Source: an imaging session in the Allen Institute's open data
# A cortical neuron whose inputs share a beat that seldom makes it burst

Several times a second, synapses scattered over the dendrites of one neuron in a mouse's visual cortex tended to release glutamate together. Branches at different depths kept the same beat, at 4 to 5 cycles per second. About eleven times a minute the beat sharpened into a volley some 20 milliseconds wide. These were the most synchronous inputs seen in an hour of recording, and one might expect them to produce the cell's largest responses.

They seldom did. Volleys were usually followed by a small, prompt response in the cell body. Its large responses came with lower, longer swells of input, which were partly set by what was on the screen. All of this comes from one neuron in one mouse, with input and output watched at the same time.

## The cell and the experiment

A pyramidal neuron in the upper layers of primary visual cortex collects thousands of excitatory synapses, from nearby cells, the thalamus and other cortical areas. Each signals by releasing glutamate. This neuron carried a green glutamate sensor, iGluSnFR4f, which reports arriving input, and a red calcium sensor, RCaMP3, which reports firing indirectly. The green signal shows what an axon delivers, not how strongly the synapse moves the cell's voltage.

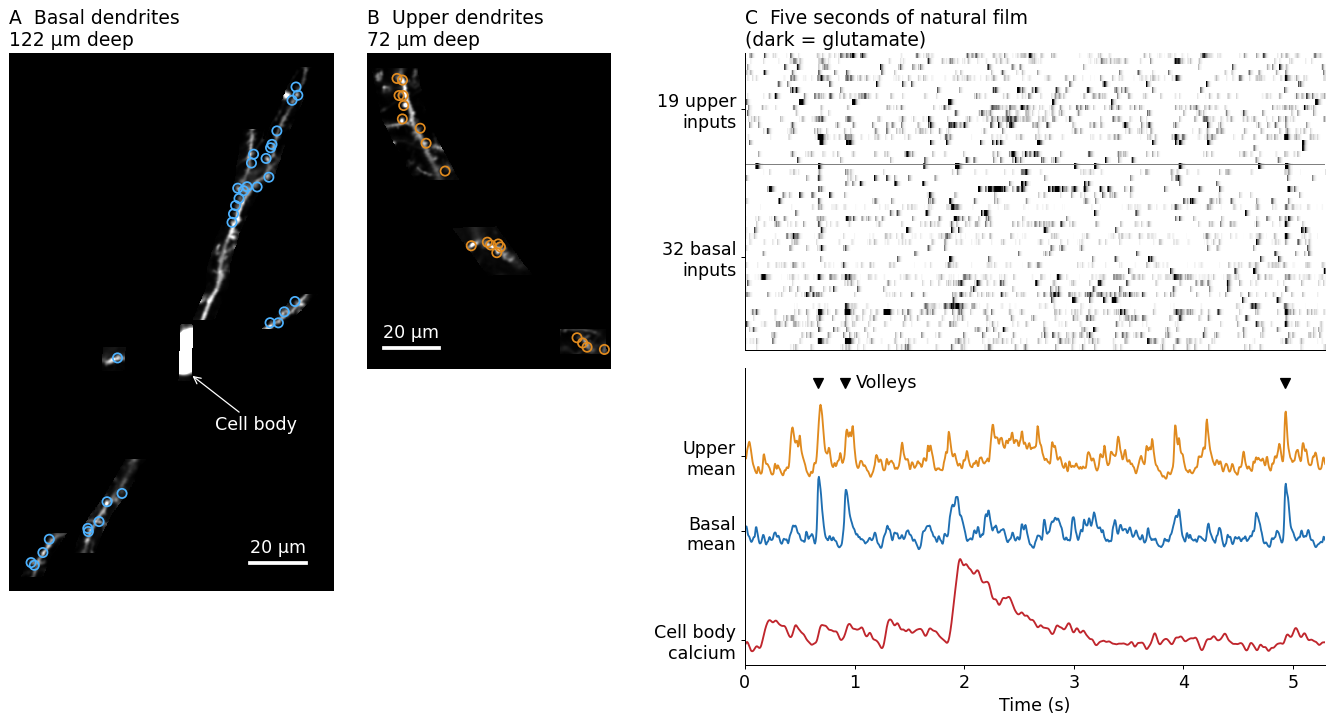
The cell body lay 122 µm deep, and the cell was presumably a layer 2/3 pyramidal neuron. A fast two-photon microscope imaged two planes at once, each about 100 times a second. One held the cell body and basal dendrites out to about 100 µm. The other, 50 µm higher, held upper branches that were probably apical. Calcium in nearly every imaged stretch of dendrite rose with calcium in the cell body, as expected if they belong to one cell.

The mouse, a four-month-old male, had no task. Over 64 minutes it saw drifting gratings in eight directions, about 20 times each. It also saw natural film clips, shuffled versions of those clips, and a five-minute film of shifting stripes called zebra noise, most of them five times. It was still for 98% of the session.

Of 108 candidate release sites, 51 responded repeatably to at least one film: 32 basal and 19 upper. These are the "inputs" below, circled in the figure. Each may contain more than one synapse. Detection depended heavily on brightness, since 28 of 35 bright sites qualified against 23 of 73 dim ones, so the rest should not be read as blind. Another 36 spots lay along seams in the scan. None responded repeatably, and they serve as controls.

## 1. Distant synapses share one beat

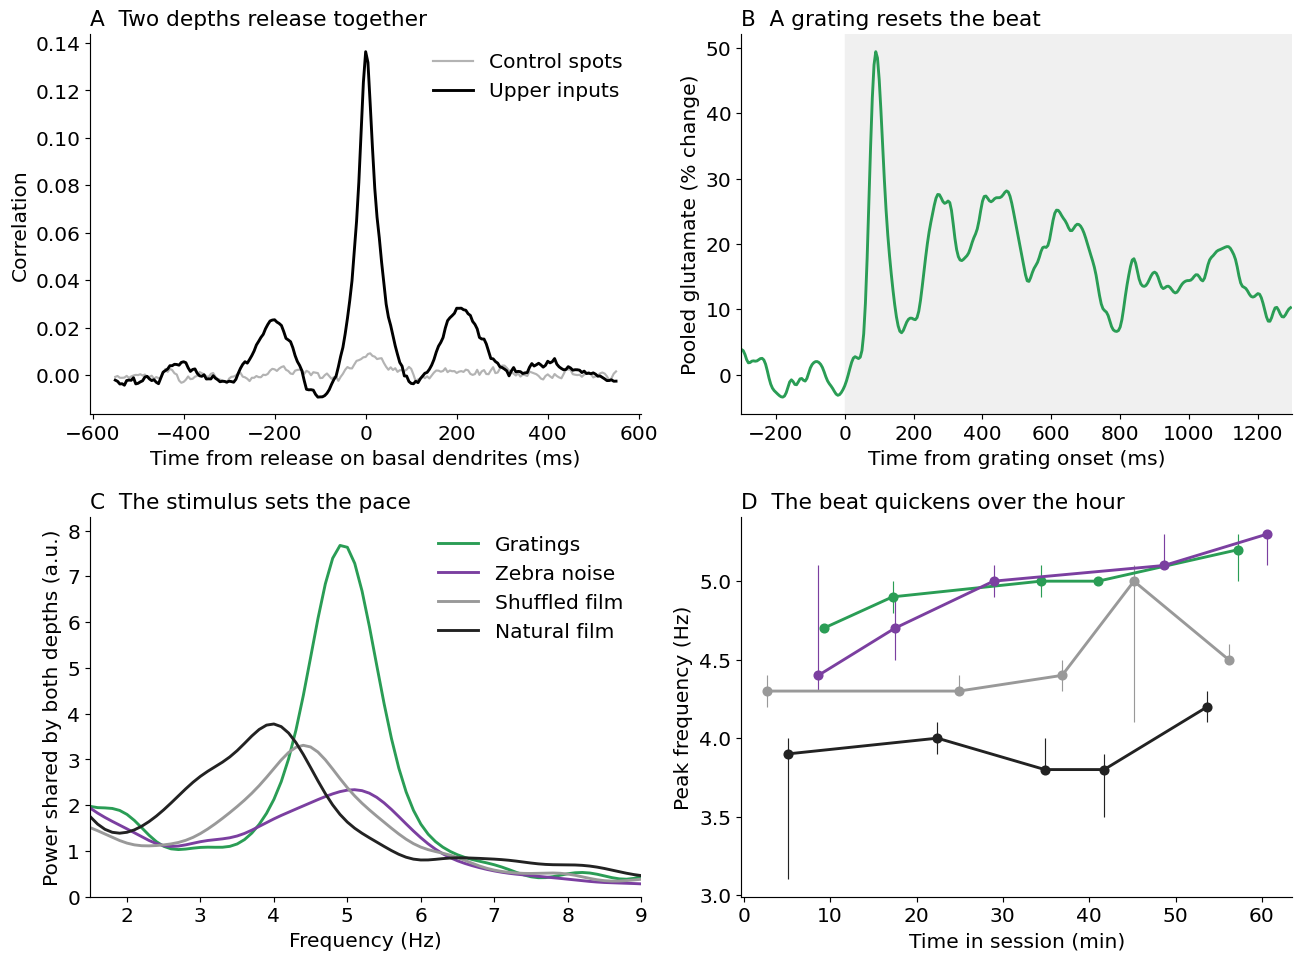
Release on basal and upper dendrites rose together, with no measurable delay between the depths. It dipped about 105 ms later and rose again at 210 ms (panel A). Of the 51 inputs, 47 followed the rhythm of the other plane, and none opposed it. Four-fifths of those followers peaked within about 9 ms of the common phase. The rhythm was a shared bias on largely independent activity: the two depths correlated at only about 0.4 in this frequency band.

The strongest moments of joint release, four standard deviations above the mean, are what I call volleys. There were 680. Sliding each input's record by up to a second left between one and nine. When either depth had a volley, release at the other depth climbed to 2.7 times its average, in a peak about 20 ms wide.

Breathing can shake the brain at similar rates, but movement is a poor explanation. It should brighten some sites while dimming others. The bright cell body showed no distinct 4 to 5 Hz peak in its green signal, and control spots shared the rhythm only a fifth as strongly as the inputs (panel A shows the dimmest of them). Grating onset also reset it (panel B). Glutamate reached half its peak at 70 ms and crested at 90 ms in both planes, then crested again near 280, 445 and 625 ms. Some of the shared signal could be glutamate spilling over from synapses on neighbouring cells, since even the cell body's green signal rose 2% during volleys.

Other work has described a 3 to 5 Hz, alpha-like rhythm in the visual cortex of awake mice and tied it to the loop between cortex and thalamus (Nestvogel and McCormick, 2022), though its origin is debated. This is probably that rhythm, seen from the receiving side of synapses. If so, it reaches a neuron as nearly simultaneous excitation on both basal and upper branches, rather than alternating between them.

## 2. The stimulus sets the pace, but seldom the timing

The beat ran at 4.0 Hz during natural film, 4.4 Hz during shuffled film, 4.9 Hz during gratings and 5.0 Hz during zebra noise (panel C). It persisted on a blank screen, at a little over 4 Hz. The stimuli were interleaved, and every showing of the long natural clip had a slower beat than every showing of zebra noise. The gratings themselves cycled at 2 Hz, so their beat was neither the stimulus frequency nor a multiple of it.

Individual beats mostly did not recur at the same point in a film. Of the 3 to 6 Hz activity shared by the two depths, about 15% repeated across showings of zebra noise, 13% across shuffled film and essentially none across natural film. A volley during natural film recurred at the same moment of another showing 3.3% of the time, against 2.6% by chance. Even the reset by a grating faded within a second, while the rhythm carried on.

Unexpectedly, the beat quickened by about 0.6 Hz over the hour (panel D). During zebra noise it rose at every showing, from about 4.4 to 5.3 Hz. During gratings it rose from 4.7 to 5.2 Hz. The trend was less clear for the films. Days of familiarity with a stimulus are known to promote 5 Hz oscillations (Gao, Lim and Chubykin, 2021), but within this one hour the rhythm during gratings grew no stronger.

Running roughly halved the rhythm's shared power, and a similar drop held within zebra noise alone. That rests on about 90 seconds of running, mostly in two bouts.

The circuit thus behaves like an oscillator with its own timing. My guess is that stronger drive shortens its recovery between beats. The typical input's glutamate was 6% higher during zebra noise, and 11% higher during gratings, than during the slower-beating films. A gradual change in arousal could explain the quickening, but no pupil or eye record was available to test this.

## 3. Volleys bring small responses, and longer swells accompany bursts

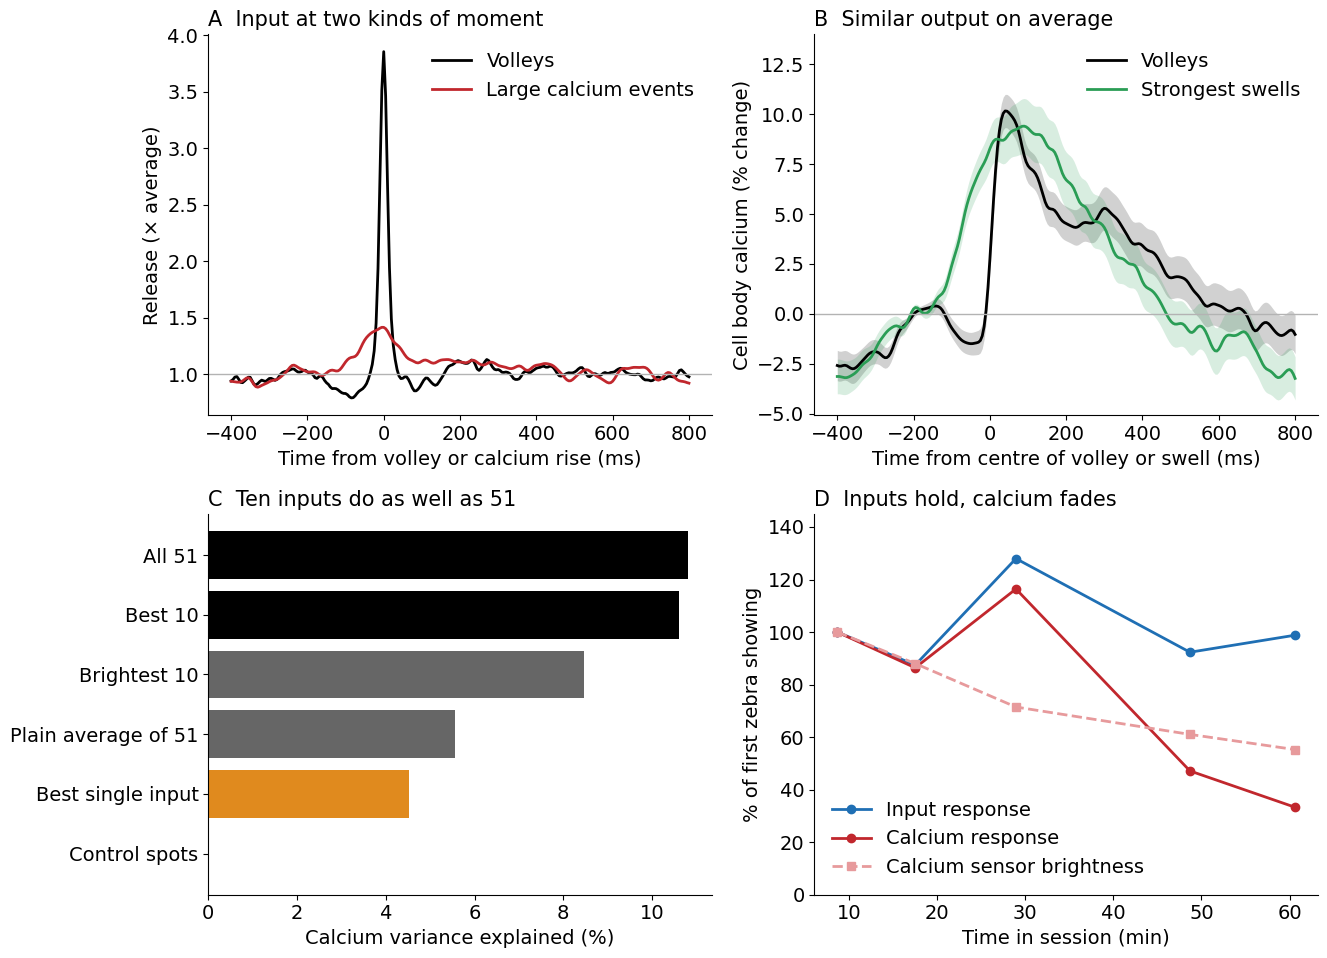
The cell body produced 530 detectable calcium events, about eight a minute. Most were modest, with a median brightening of 30%, while the largest nearly tripled its fluorescence. I treat events above 50% as probable bursts of spikes. The comparisons here use the first half of the session, when the calcium signal was strongest.

Volleys did reach the output. Calcium rose after 76% of them, against 45% of random moments, and the average rise peaked at about 10% (panel B). One volley in six came with a small calcium event, eight times the chance rate, perhaps reflecting a spike or two. But only 1 to 2% of 309 volleys led to a large event. Of 81 large events, only four coincided with a volley, where chance would give about two.

The input around large events had a different shape (panel A). In the central 45 ms, release was just 1.4 times average, compared with 2.7 times during volleys. It began climbing about 100 ms beforehand, however, and stayed raised afterwards. Large and small calcium events had the same peak input. They differed in the surrounding quarter of a second, when release was 19% above average for large events and 4% for small ones. Much of this swell was set by the film. At the same moments in other showings, release was still 10% above average.

Swells were no sure trigger, though. The 300 or so strongest quarter-second swells raised calcium by about 9% on average, no more than volleys did (panel B). Some 5% of them came with a large event, three times the rate for volleys, and together they accounted for only a fifth of the large events. The link between event size and the breadth of input was weak, a correlation of 0.22. Volleys that happened to be followed by extra release did not evoke clearly larger responses.

Nor did more volleys mean more output. Over the whole session, natural film brought twice as many volleys as zebra noise, 16 against 8 a minute, yet fewer calcium events, 6 against 10 a minute.

A volley may simply be too brief to sustain a burst. Over a quarter of a second it added only about a third as much glutamate as a strong swell, which would also have more time to engage NMDA receptors. A network-wide volley may also recruit inhibitory cells, which close the window for firing almost at once. Inhibition and voltage were not measured, so both ideas remain guesses. The second fits the report that 3 to 5 Hz oscillations reduce the responsiveness of visual cortical neurons (Einstein and colleagues, 2017).

## 4. Ten inputs predict the cell as well as all 51

Together, the inputs predicted 11% of the variance in the cell body's calcium, judged on stretches of time not used for fitting (panel C). Control spots and time-shifted inputs predicted none. Basal and upper inputs did about equally well alone, at 7% and 8%. The total is modest, but these inputs are a tiny sample of the cell's synapses.

The prediction was concentrated. Ten inputs did as well as the full set, partly because bright sites give cleaner signals: the ten brightest alone reached 8.5%. A single input on an upper branch explained 4.5%, against 5.6% for the plain average of all 51. Its release doubled in the 50 ms before the steepest rise in calcium. The inputs that tracked the cell early in the session also tracked it late, with a correlation of 0.90 between halves.

Faithful reporters of the screen tended to predict the cell better (rank correlation 0.54), but faithfulness was not enough. The most repeatable input of all, which correlated at 0.60 between showings of zebra noise, explained just 0.3% of the output.

Against any simple split into "rhythm inputs" and "useful inputs", the sites that followed the beat most closely also tracked the cell best (rank correlation 0.83). Brighter sites score better on both counts, which inflates that figure. Still, the same synapses seem to take part in both volleys and swells. The best predictors may come from cells that belong to the same active group as this neuron. They need not be its strongest synapses.

## 5. Direction preference is already present in a mixed set of inputs

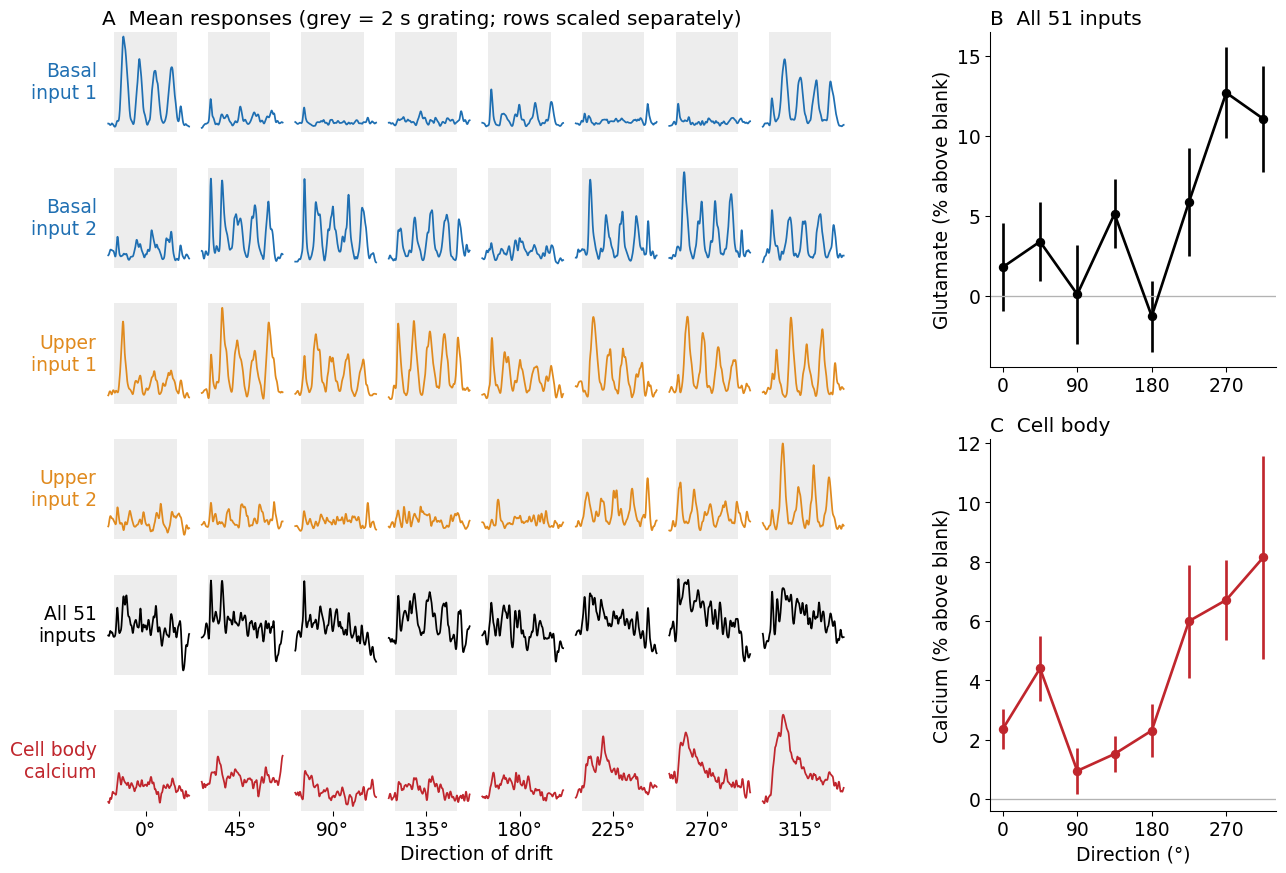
The cell preferred gratings drifting at 270° and 315°, with 225° close behind. Its calcium response to the best two averaged 7.4% above the blank screen, against 1.2% for the opposite directions.

Its inputs were far more varied. Twenty-four of the 51 responded differently to different gratings, and their preferences covered seven of the eight directions. Most cared chiefly about the orientation of the bars, and fewer than ten clearly told their best direction from its opposite. Some were sharply selective, while others answered almost any grating. Twelve of the 24 preferred one of the cell's two best directions, twice the number expected from an even spread. The input that best predicted the cell, upper input 2 in the figure, had nearly the same tuning. The highly repeatable but uninformative one is basal input 1.

Pooled glutamate rose 11 to 13% above blank for the cell's preferred directions and 0 to 5% for their opposites. Its tuning correlated with the cell's at 0.70, even when the two were measured on separate trials. Calcium imaging of dendrites has shown that a neuron's inputs are mixed (Jia and colleagues, 2010) and that their sum leans towards its preferred orientation (Chen and colleagues, 2013). Here the bias appears in the transmitter itself, so it exists before the dendrite does anything to the signal.

The preference took time to appear. The opening response, 50 to 150 ms after onset, showed no detectable tuning in either pooled input or output, although ten individual inputs already distinguished the gratings. Between 150 and 550 ms, both pooled input and output favoured the preferred directions over their opposites. The cell seems to hear first that something has appeared, and then which way it is moving, perhaps simply because the bars need time to move.

Thirty-three inputs pulsed with each passing bar, as cells with separate light and dark subregions do. They pulsed at different phases. At the two preferred directions their ripples cancelled to 2% and 13% of what perfect alignment would give, leaving a nearly steady drive. Random phases would leave about 20%, so this needs no special wiring. Nor did it explain the cell's preference. Of two directions the cell hardly answered, 135° left 45% of the ripple and 90° only 13%.

## 6. Inputs resemble the cell more than they resemble each other

Zebra noise drove the inputs far more repeatably than natural film. Among the 35 bright sites, the median correlation between showings was 0.075 for zebra noise, 0.024 for natural film and 0.012 for shuffled film. Zebra noise beat natural film at 32 of the 35. The cell body followed the same order, at 0.24, 0.08 and 0.02. Measurement noise depresses all these values. Dense, high-contrast edges probably explain the advantage, although unmeasured eye movements could contribute.

The inputs responded to largely different moments of the zebra film. Among those with the clearest responses, the repeatable parts of two inputs' activity had a median correlation of only 0.07. The typical input resembled the cell more, at 0.19, and the pooled input resembled it at 0.65. Simple summing is enough to produce this pattern, since the typical input also resembled the sum of the others, at 0.30. Many small, shared biases add up while individual differences cancel.

Neighbours on a dendrite were at most slightly more alike. Inputs 2 to 10 µm apart correlated at 0.13, against 0.08 for more distant pairs, a difference on the edge of chance. Other work has found that nearby spines share visual features (Iacaruso and colleagues, 2017), and 41 close pairs are too few to settle the matter here.

The most tightly linked pair was in fact 122 µm apart, on basal dendrites on opposite sides of the cell body. Their trial-to-trial fluctuations correlated at 0.28, ten times the median of 595 pairs, and they shared bursts lasting a few hundred milliseconds. One axon may contact both branches. Yet one site often burst without the other, and their grating responses differed, so two closely coupled source cells are also plausible. The next closest pair, at 0.23, joined a basal site to an upper one.

## 7. The output signal faded while the inputs held steady

Across five showings of zebra noise, the inputs' responses showed no downward trend. The cell body's response fell to about a third of its starting size, mostly in the last two showings (panel D of the third figure). All but one of its 82 large events occurred in the first half of the session.

It is tempting to read this as a neuron habituating to unchanged input. A duller explanation is at least as likely. The red sensor's resting brightness fell by 45% over the same showings, and red responses faded in the dendrites too. The small calcium steps after volleys also shrank several-fold. Bleaching against a fixed background would shrink every kind of response in this way, but so would a real loss of excitability, and this recording cannot separate the two. The firmer result is on the input side: an hour of repeated viewing did not measurably weaken the visual signal delivered to these synapses.

## What this cell suggests

This neuron received two overlapping patterns, apparently through the same synapses. One was fast, widely shared and timed mostly by the brain itself. The other was slower, tied more closely to the stimulus and biased towards the cell's own preferences. Both reached the output, but the cell's large responses went more often with the second. Whether inhibition or mere brevity limits the volleys, and whether other neurons treat them the same way, would take voltage recordings and more cells to settle.

